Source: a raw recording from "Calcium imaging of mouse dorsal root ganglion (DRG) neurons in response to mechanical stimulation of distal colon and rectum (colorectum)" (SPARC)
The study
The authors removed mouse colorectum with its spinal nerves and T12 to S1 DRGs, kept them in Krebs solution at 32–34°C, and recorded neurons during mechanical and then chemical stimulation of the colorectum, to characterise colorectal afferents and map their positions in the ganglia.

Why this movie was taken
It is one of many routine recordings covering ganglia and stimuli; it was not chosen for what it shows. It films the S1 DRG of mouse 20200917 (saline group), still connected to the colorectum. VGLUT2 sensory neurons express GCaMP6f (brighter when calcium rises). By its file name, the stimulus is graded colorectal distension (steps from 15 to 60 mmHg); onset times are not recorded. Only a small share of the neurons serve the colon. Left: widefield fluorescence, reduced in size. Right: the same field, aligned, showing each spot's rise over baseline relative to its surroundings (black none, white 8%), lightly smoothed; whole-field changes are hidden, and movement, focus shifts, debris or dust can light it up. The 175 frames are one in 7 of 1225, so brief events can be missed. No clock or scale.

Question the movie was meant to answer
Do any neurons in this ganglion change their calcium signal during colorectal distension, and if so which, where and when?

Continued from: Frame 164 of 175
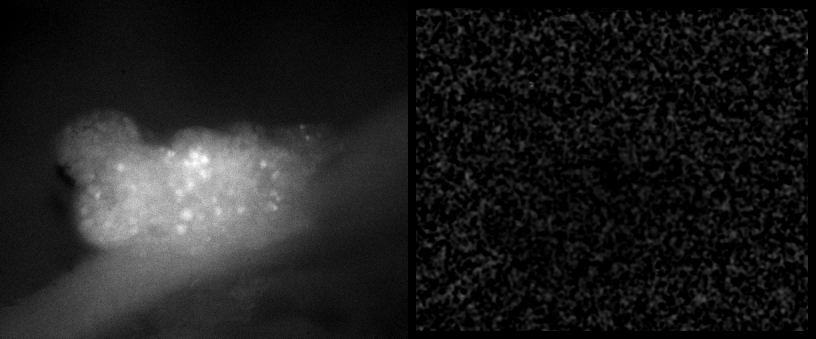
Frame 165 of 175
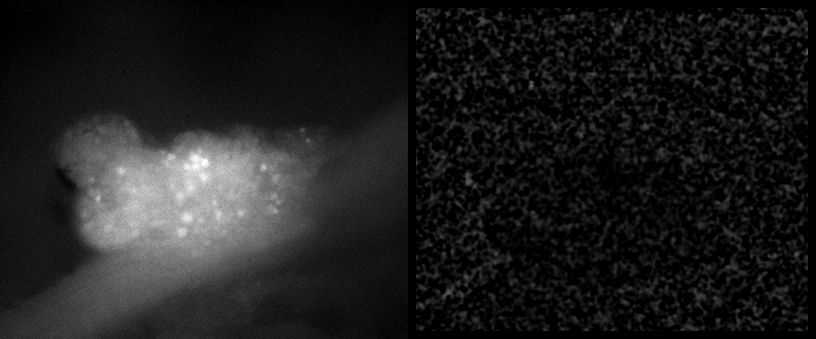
The ganglion is carried toward its nerve trunk once more, and no neuron visibly responds. Lobes, somata and the tight cluster shift together by about a third of a soma's width within one interval, keeping their spacing, so the tissue is again being moved as a block. The shift has the direction of the four earlier returns and comes about 35 frames after the last, but it is much smaller and no move away from the trunk precedes it. Another recording of this ganglion, which otherwise moves on the same timetable, shows no shift here. A slip of the relaxing tissue or a disturbance of the preparation is therefore likelier than a pressure change.

Some somata look slightly crisper, as after earlier returns. The rise-over-baseline map shows only a weak point at the lobed margin and faint speckle along the lower lobe's border with the trunk, better explained by movement than by calcium. The neuron below the tight cluster stays dark.

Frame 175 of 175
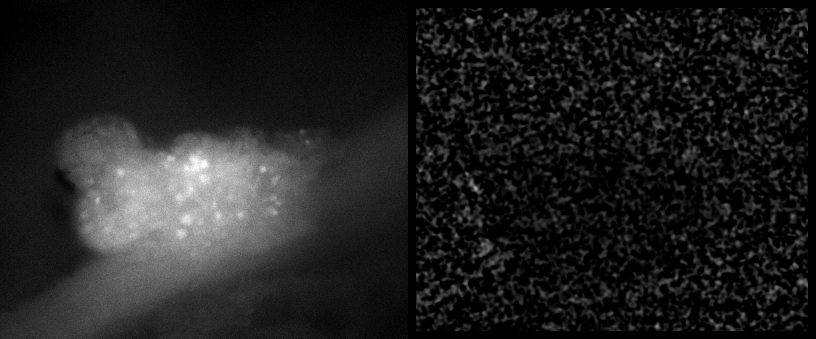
The ganglion ends the recording nearly still, with no neuron responding after the last small shift. Lobes, somata and trunk slip by less than a quarter of a soma's width, and no move away from the trunk follows, so that shift resembles drift rather than a distension step. Weak signals rise along the lower-lobe border with the trunk from frame 167 and persist in patches, following tissue boundaries as they did after earlier shifts. The stronger grain in the final frame covers empty bath as well as tissue, so it is imaging noise, not calcium.

Over the whole movie, two neurons give convincing small transients: one near the base of the upper lobe, peaking at frame 46, and one between the tight cluster and the trunk, at frames 69 and 87. The first began soon after the second displacement, probably a pressure step; the second fired once between suspected steps and once within one. Neither repeated consistently from step to step, so neither can be established as a colorectal afferent. Others may be absent from this view, too deep, or blurred during the largest displacement. This near silence does not show that S1 lacks them: in earlier work about 8% of recorded lumbosacral colorectal afferents lay in S1 (PMC6513768).

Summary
The S1 ganglion holds sensory somata, a minority of which should serve the colorectum. Stretch of the gut wall triggers spikes in colorectal afferents; when these invade the soma, calcium enters and GCaMP6f brightens, then dims as calcium is cleared.

What changed most here was position. The ganglion was carried away from its nerve trunk near frames 8, 40, 73 and 105, stayed there about 24 frames each time, and returned near 32, 65, 98 and 130, with somata keeping their spacing. Each displaced stretch lasts 4 to 5 s if the recording lasts 30 to 35 s. Four such stretches match the four 5 s pressure steps used in this kind of preparation (PMC6513768), so the displacements probably mark distension and the returns its release. The fourth was the largest, nearly three soma widths. A small slip at 165 does not belong to the series.

Two dim neurons gave compact calcium transients of about 5 to 6%: one near the base of the upper lobe (frames 44–50), and one between the tight cluster and the trunk (69–72 and 87–89, perhaps also 64). Weak signals on bright somata and tissue edges followed position, so they fit focus or tilt.

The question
Possibly two neurons, but neither can be assigned a distension response. The lobe-base neuron fired about 4 frames, under a second, after the second displacement, as an afferent excited early in a step might, but it was silent in the first, third and fourth. The neuron near the trunk fired between the suspected second and third steps and in the middle of the third, which fits spontaneous firing at least as well. A point near the tapering end (100–101), a patch late in the fourth stretch (122–129) and a rise at 157 are no stronger than the artefacts. Strong, sustained firing in shallow somata is unlikely during the first three displaced stretches; the fourth was blurred. Brief, weak or deep responses could be missed, and pressure was not recorded.

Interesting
1. The ganglion moves on a timetable of 32 to 33 frames, and another recording of it under the same stimulus follows the same timetable at nearly the same frames. That the movement is timed is nearly certain; that displacement means pressure is likely but unproven. Spontaneous contractions would be unlikely to repeat so exactly. Test: record pressure alongside, and repeat the sequence with the valves closed.

2. One neuron fired at frames 69 and 87, at the same place in the tissue although the tissue had moved. A real transient is fairly likely; its cause is uncertain, as injured or sensitised sensory neurons can fire spontaneously. Neither it nor the lobe-base neuron fired visibly in the other recording, where focus may differ. Test: long recordings without distension, then repeated steps at this focus, and with sodium channels blocked (tetrodotoxin plus a blocker of resistant channels).

3. A few dozen somata, some tightly clustered, stay bright throughout. They may express more GCaMP6f, lie shallower, or hold high calcium after dissection injury. The pattern is certain, the reason unknown. Test: nerve stimulation and high potassium to show whether they can respond, a viability dye, and depth imaging.

